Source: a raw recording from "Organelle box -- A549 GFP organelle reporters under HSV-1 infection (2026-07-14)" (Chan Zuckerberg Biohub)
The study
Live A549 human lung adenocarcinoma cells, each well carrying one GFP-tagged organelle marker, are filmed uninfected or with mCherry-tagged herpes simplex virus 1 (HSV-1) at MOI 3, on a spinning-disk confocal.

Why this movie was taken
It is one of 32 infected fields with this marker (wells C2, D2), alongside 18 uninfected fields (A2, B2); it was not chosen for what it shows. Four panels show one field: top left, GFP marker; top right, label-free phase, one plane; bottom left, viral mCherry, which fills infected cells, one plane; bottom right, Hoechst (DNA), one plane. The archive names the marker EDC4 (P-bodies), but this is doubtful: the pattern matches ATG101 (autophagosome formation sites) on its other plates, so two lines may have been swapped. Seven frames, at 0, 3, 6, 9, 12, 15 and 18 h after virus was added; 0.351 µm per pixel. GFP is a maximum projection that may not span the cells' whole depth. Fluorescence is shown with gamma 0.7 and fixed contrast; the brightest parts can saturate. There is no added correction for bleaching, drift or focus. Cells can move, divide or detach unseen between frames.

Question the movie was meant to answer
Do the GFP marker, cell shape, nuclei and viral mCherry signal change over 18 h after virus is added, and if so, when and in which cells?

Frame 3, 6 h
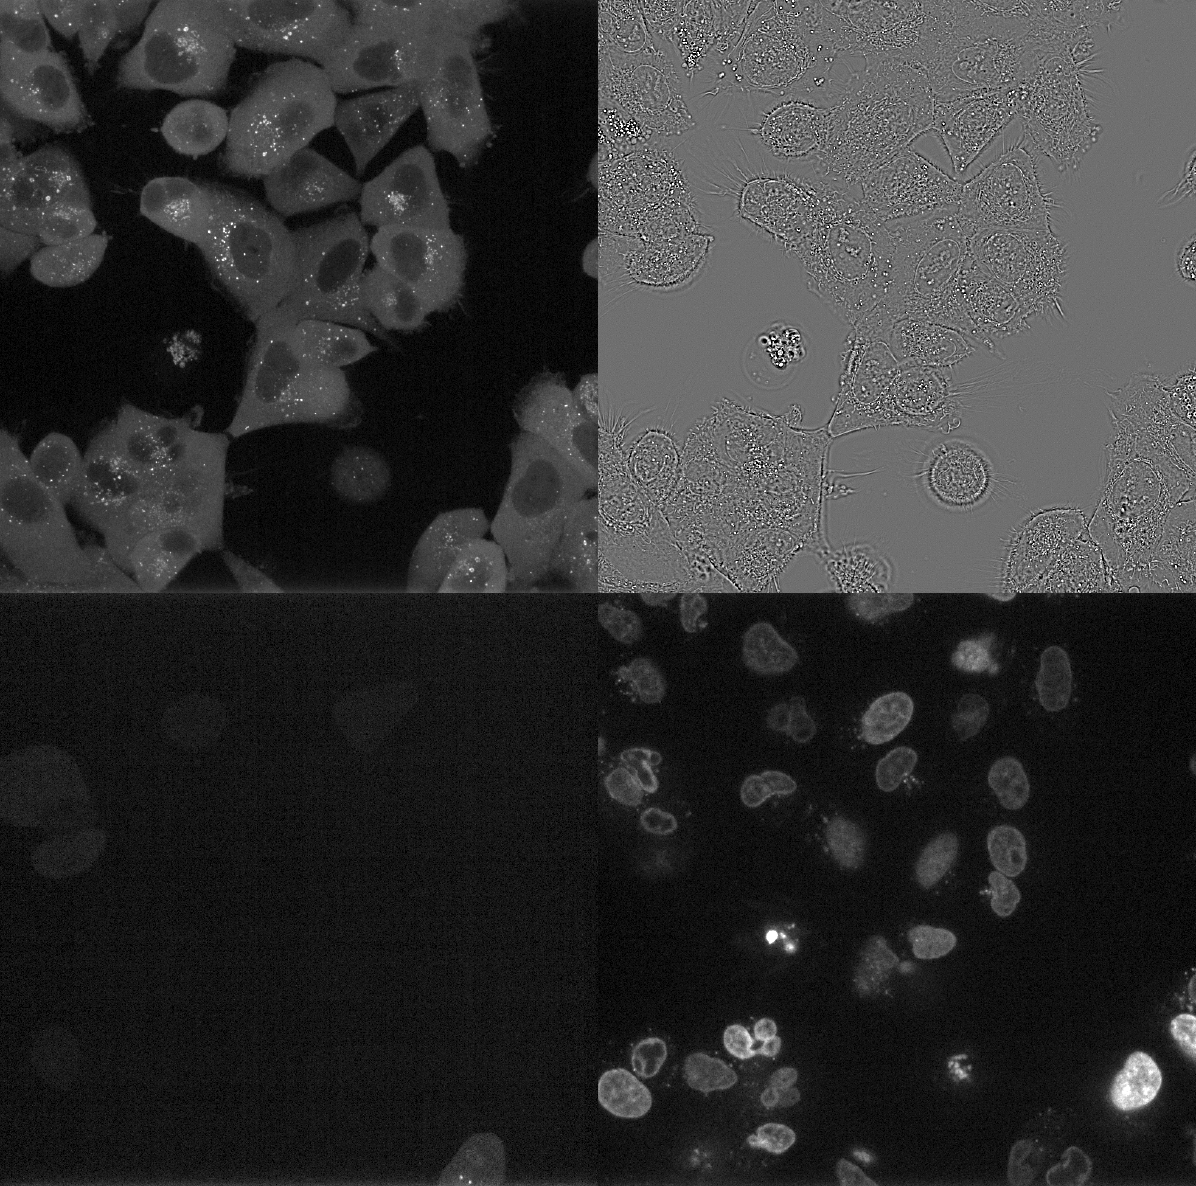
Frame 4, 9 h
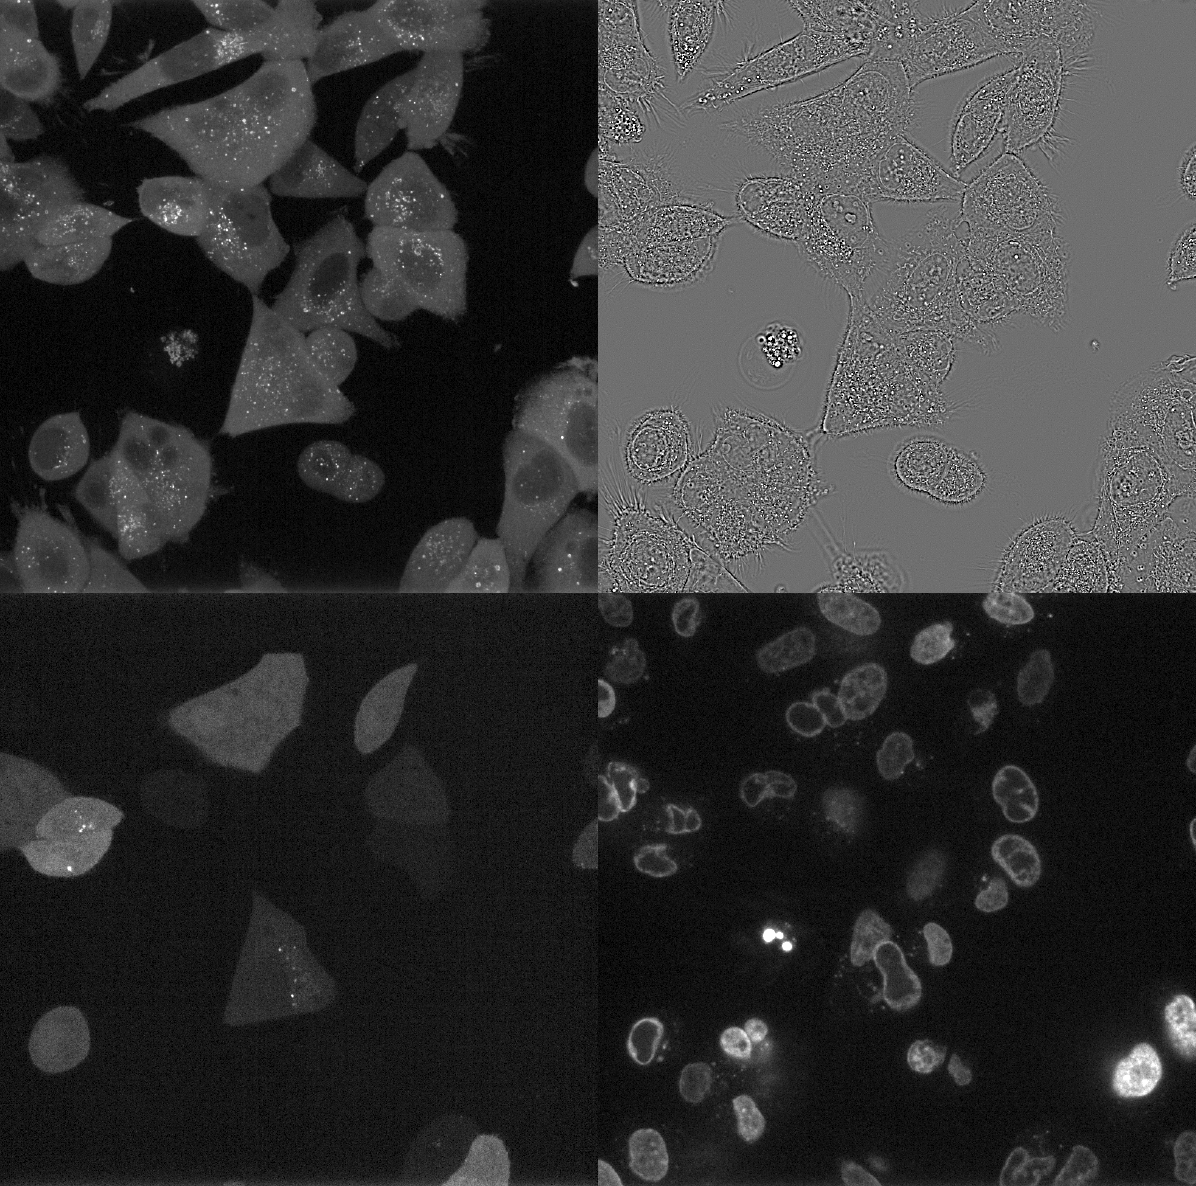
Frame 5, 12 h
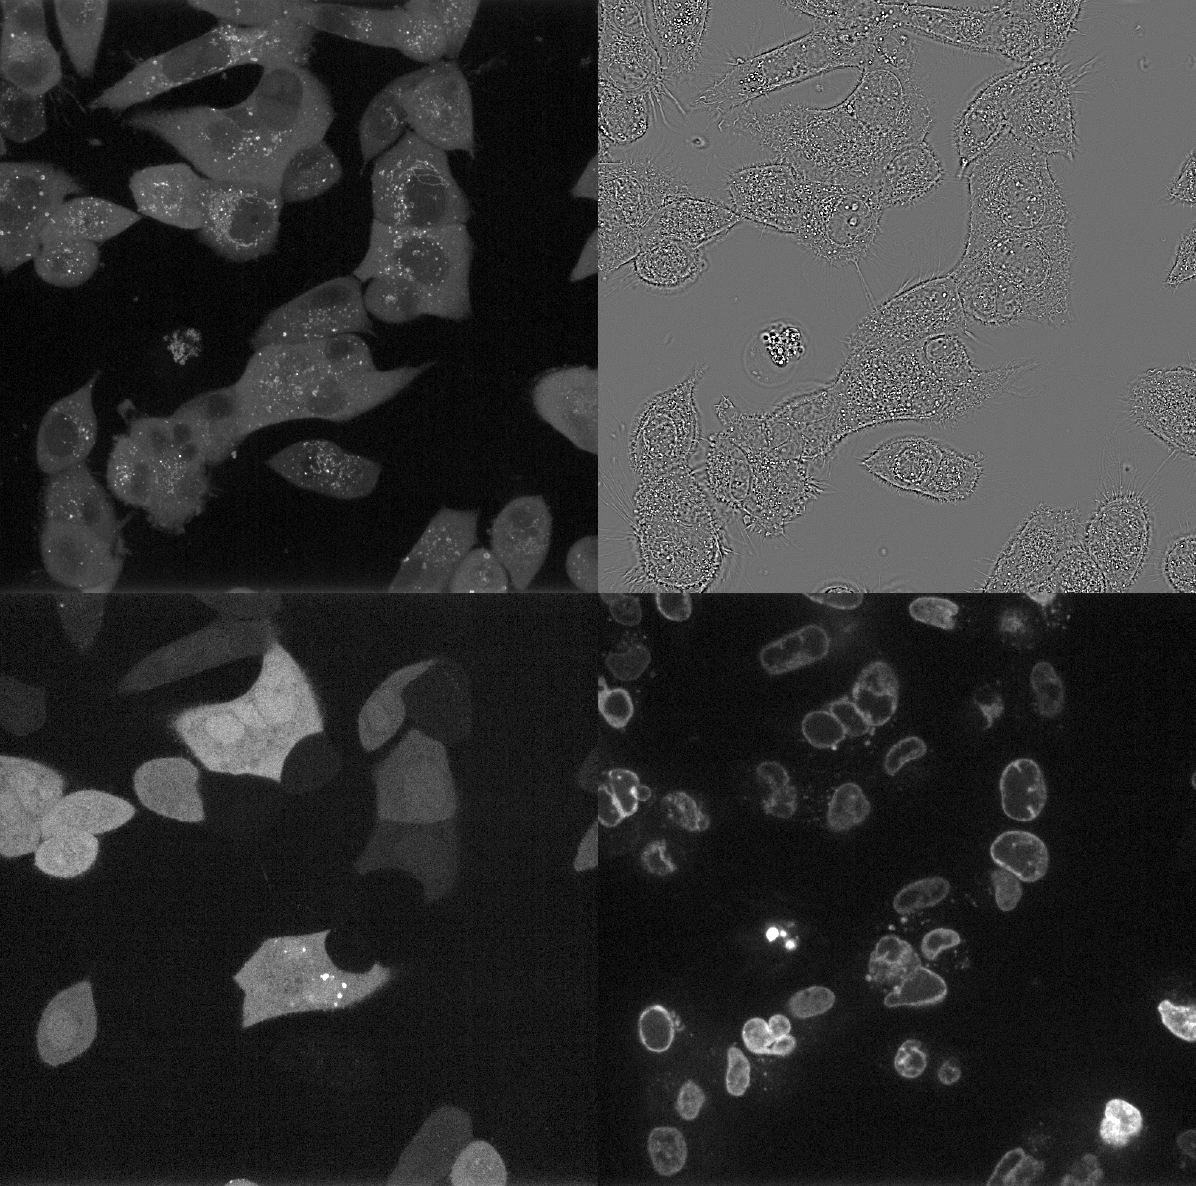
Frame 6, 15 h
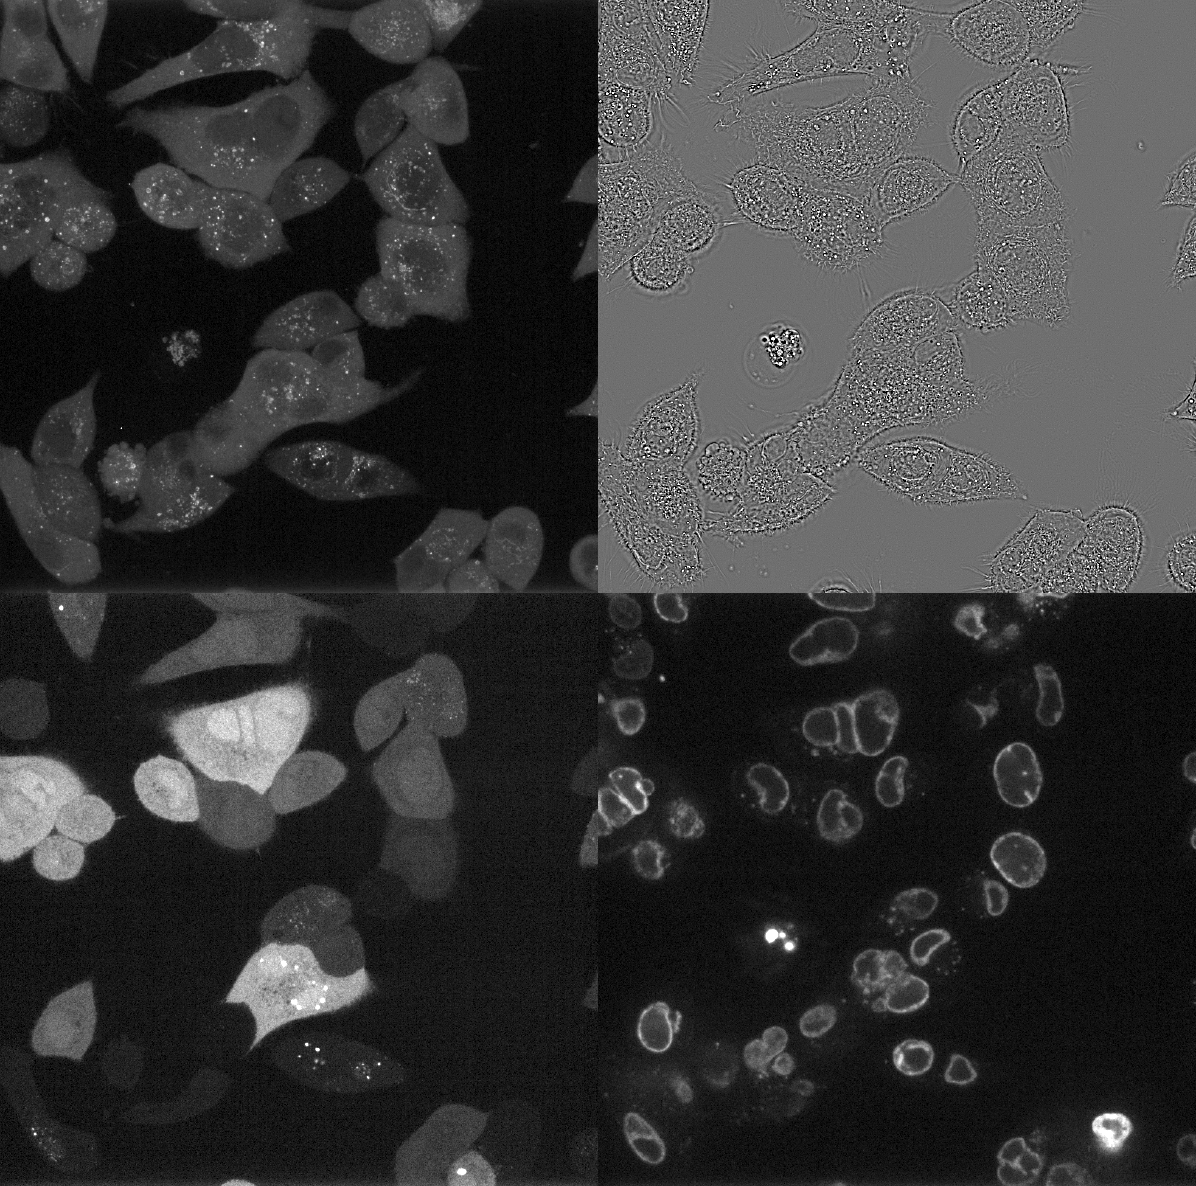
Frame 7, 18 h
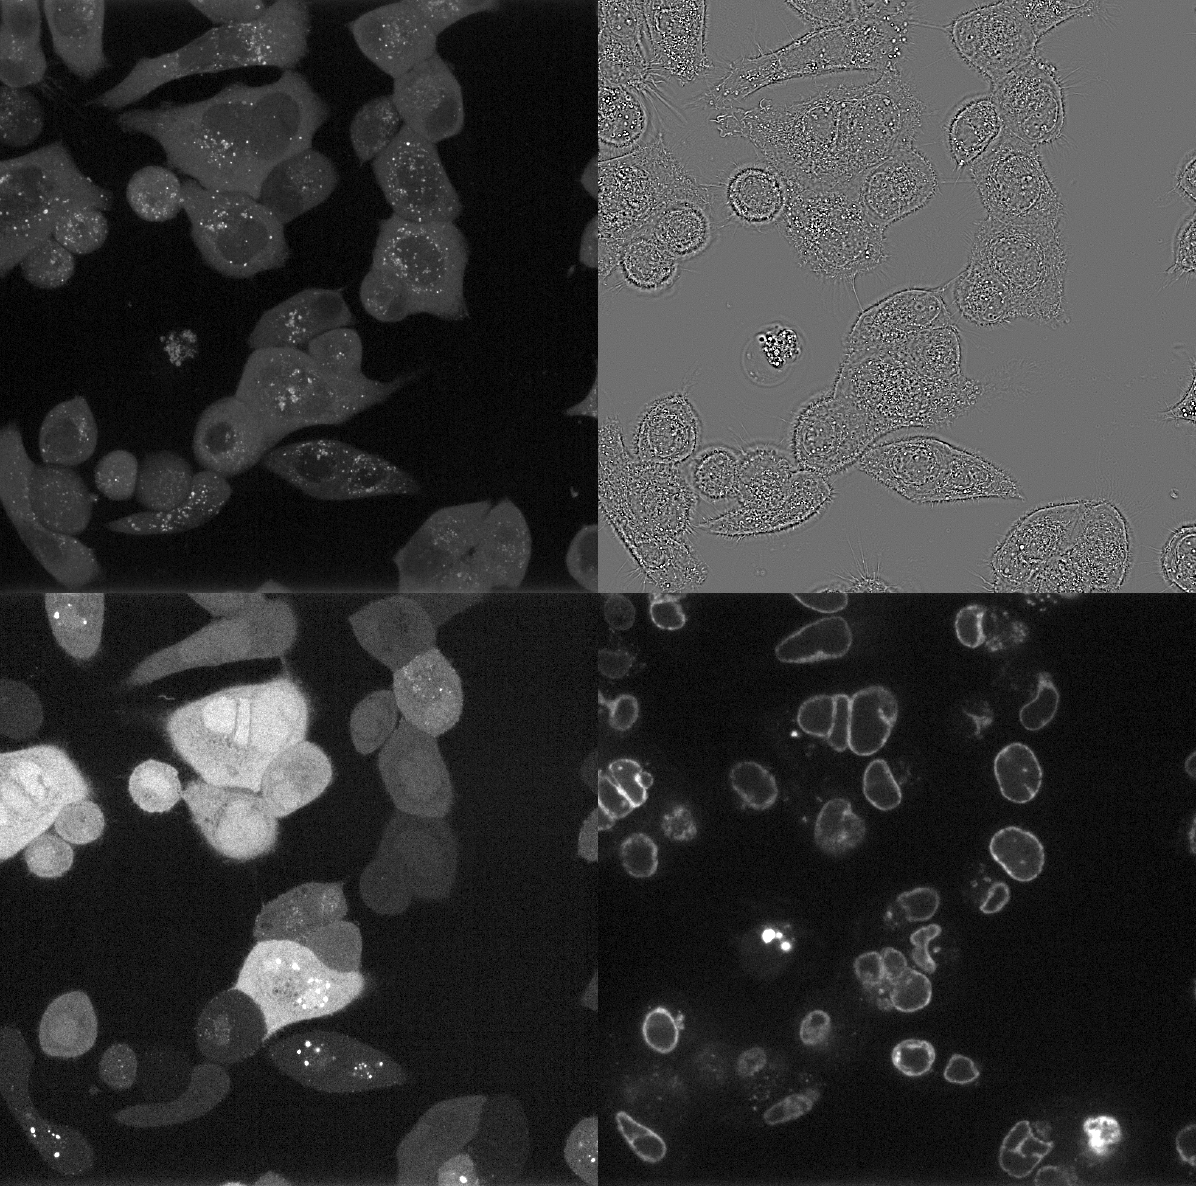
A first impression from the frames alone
GFP-tagged protein reorganises into a transient thread-like network around the nucleus near the onset of viral expression. Seen: at 12 h the ringed cell, then barely mCherry-positive, has threads encircling its nucleus in place of its punctate cluster, and one of the right-hand pair has looping threads. By 15 h the ringed cell has clear mCherry and only scattered puncta. Known: P-bodies are normally round condensates, whereas autophagy-initiation proteins can associate with ER or other membrane tubules. Inference: the protein may coat membrane or filaments in a short window around early viral expression, and may disperse as late viral proteins accumulate. Earlier notes record similar threads in other infected fields but not in ordinary-sized uninfected cells. With 3 h sampling, neither their duration nor their exact order relative to mCherry is fixed.

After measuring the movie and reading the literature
Protein spots become threads in herpes-infected cells
In a minority of lung cells in herpes-infected wells (about ten cells found in four fields), a fluorescent protein normally seen as dots near the nucleus appears for a few hours as long thin threads, and no definite long threads were found in the two uninfected fields examined.

Tests that could not be run come first: there are no z-stacks, membrane markers, confirmation of the tagged gene, or stressed uninfected controls. What follows establishes a change of pattern, not its cause.

In some cells of HSV-1-infected wells, a GFP-tagged protein normally in the cytosol and in small spots beside the nucleus takes a thread-like form. In the ringed cell, spots at 9 h become at 12 h a mesh with lines along the nuclear rim, and are scattered spots by 15 h. In the upper right-hand cell, threads loop over the nucleus at 12 h, one arc remains at 15 h, and spots at 18 h. The observation is confirmed in both.

It repeats in 3 of 3 other infected fields, in both wells. The clearest example is a giant multinucleate cell whose threads run around and between nuclei at 12 h, with shorter ones at 15 and 18 h. With labels hidden, definite threads were found in 9 of 54 late infected candidates, 0 of 70 uninfected and 0 of 20 from infected wells at 0-3 h. Those 9 lie in 6 cells, so the honest comparison is by field: 4 of 4 infected, 0 of 2 uninfected, p about 0.07. Random crops gave 4 of 75 against 0 of 75, not significant. Threads are therefore uncommon, found in about ten cells in all. Automated measures failed to separate the groups, and half of the doubtful lines were in uninfected cells.

Could the projection make them? Rows of spots, or spots moving during the stack, might be drawn as lines, and overlaps at different depths might look like branches; gamma makes faint lines more visible. Four of five traced threads are more continuous than nearly all uninfected spot-to-spot paths, but the 12 h right-hand loop is matched by 13%. I think an artefact unlikely, not excluded.

Timing supports the first reader only in part. Of eight thread cells assessed, one was barely mCherry-positive, two were at background and five clearly positive, typically 3-6 h after first signal. Transience is better supported: 6 of 7 followable cells lost their threads within two frames.

The likeliest basis, inferred, is tubulated membrane. HSV-1 draws its envelope from recycling endosomes, with long tubules on CHMP4C depletion, and TBC1D14 overexpression makes ULK1-positive tubulated recycling endosomes. What remains new is such threads of this protein in otherwise unperturbed infected cells; searches found no report, and the record has no paper. Lysosomal tubules, cytoskeletal coating and general stress remain live. Genotyping the tag and fast z-stacks with Rab11, LAMP1 and tubulin markers would decide.

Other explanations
1. Lysosome/autolysosome tubulation, the spots being GFP or autofluorescence in lysosomes. For: perinuclear spots; bright debris. Against: nothing decisive. About 0.25, within the tubule total.
2. Coating of microtubules or intermediate filaments rearranged by infection. For: perinuclear arcs. Against: loops and few threads per cell. About 0.2.
3. Nuclear-envelope or ER folds, or nuclear-envelope-derived autophagy. For: threads follow the nuclear rim in places. Against: others cross the nucleus and cytoplasm. One-plane Hoechst makes alignment untestable. About 0.1.
4. Projection artefact: rows of spots merged, or moving spots drawn as trails while the stack was taken. For: automated counts did not separate groups; the 12 h right-hand loop is matched by 13% of null paths. Against: smooth lines of 10-27 µm, four of five rare among null paths; spots are as abundant in controls without such lines. About 0.15.
5. General stress, rounding or fusion rather than a specific viral effect. For: infected fields retract and the best example is a giant cell; a giant uninfected cell has a short line. Against: no long threads in the controls, but no stressed control exists. About 0.35 as the cause; compatible with the tubule explanation.

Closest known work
Nearest, PMC4741301 (opened at passages): states that TBC1D14 overexpression makes an enlarged ULK1-positive tubulated recycling endosome (citing Longatti 2012). Same: autophagy-initiation machinery on tubules. Differs: overexpression, no virus, not ATG101, not shown to be transient.
PMC8262985 (opened at passages): HSV-1 uses recycling endocytic membranes for its envelope; in infected CHMP4C-depleted cells about 25% show long thin CD71 tubules from the MTOC. Same: virus and long thin tubules. Differs: needs depletion, HeLa, transferrin receptor, tubules running outward.
PMC5891424 (opened at passages): SNX18-induced recycling-endosome tubules carry ATG9A, ATG16L1 and LC3. Differs: no virus.
PMC11445146 (opened at passages): endosomal tubulation early in mouse cytomegalovirus infection. Differs: betaherpesvirus, lasting compartment, other markers.
PMC9124743 (not opened; abstract opening only): Rab11 endosomes in coronavirus egress.
Searches on HSV with ULK1/ATG13/ATG101 and with EDC4/P-bodies returned no description of this. Left as new: threads of this tagged protein in unperturbed HSV-1-infected cells, appearing and mostly disappearing in live cells.

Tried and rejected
Two ridge detectors and a random-pair path scan failed to separate infected from uninfected fields: cell borders, cytoplasm between nuclei and dense rows of spots were picked up. The detector was then used only to propose candidates for label-hidden scoring. Rejected: that threads are limited to barely mCherry-positive cells (1 of 8). Withdrawn from my first draft: the candidate-level p value as main evidence, and 'mostly gone at 15 h' for the giant cell, which keeps shorter threads. Not done: z-stacks, size-matched controls, remaining uninfected fields.

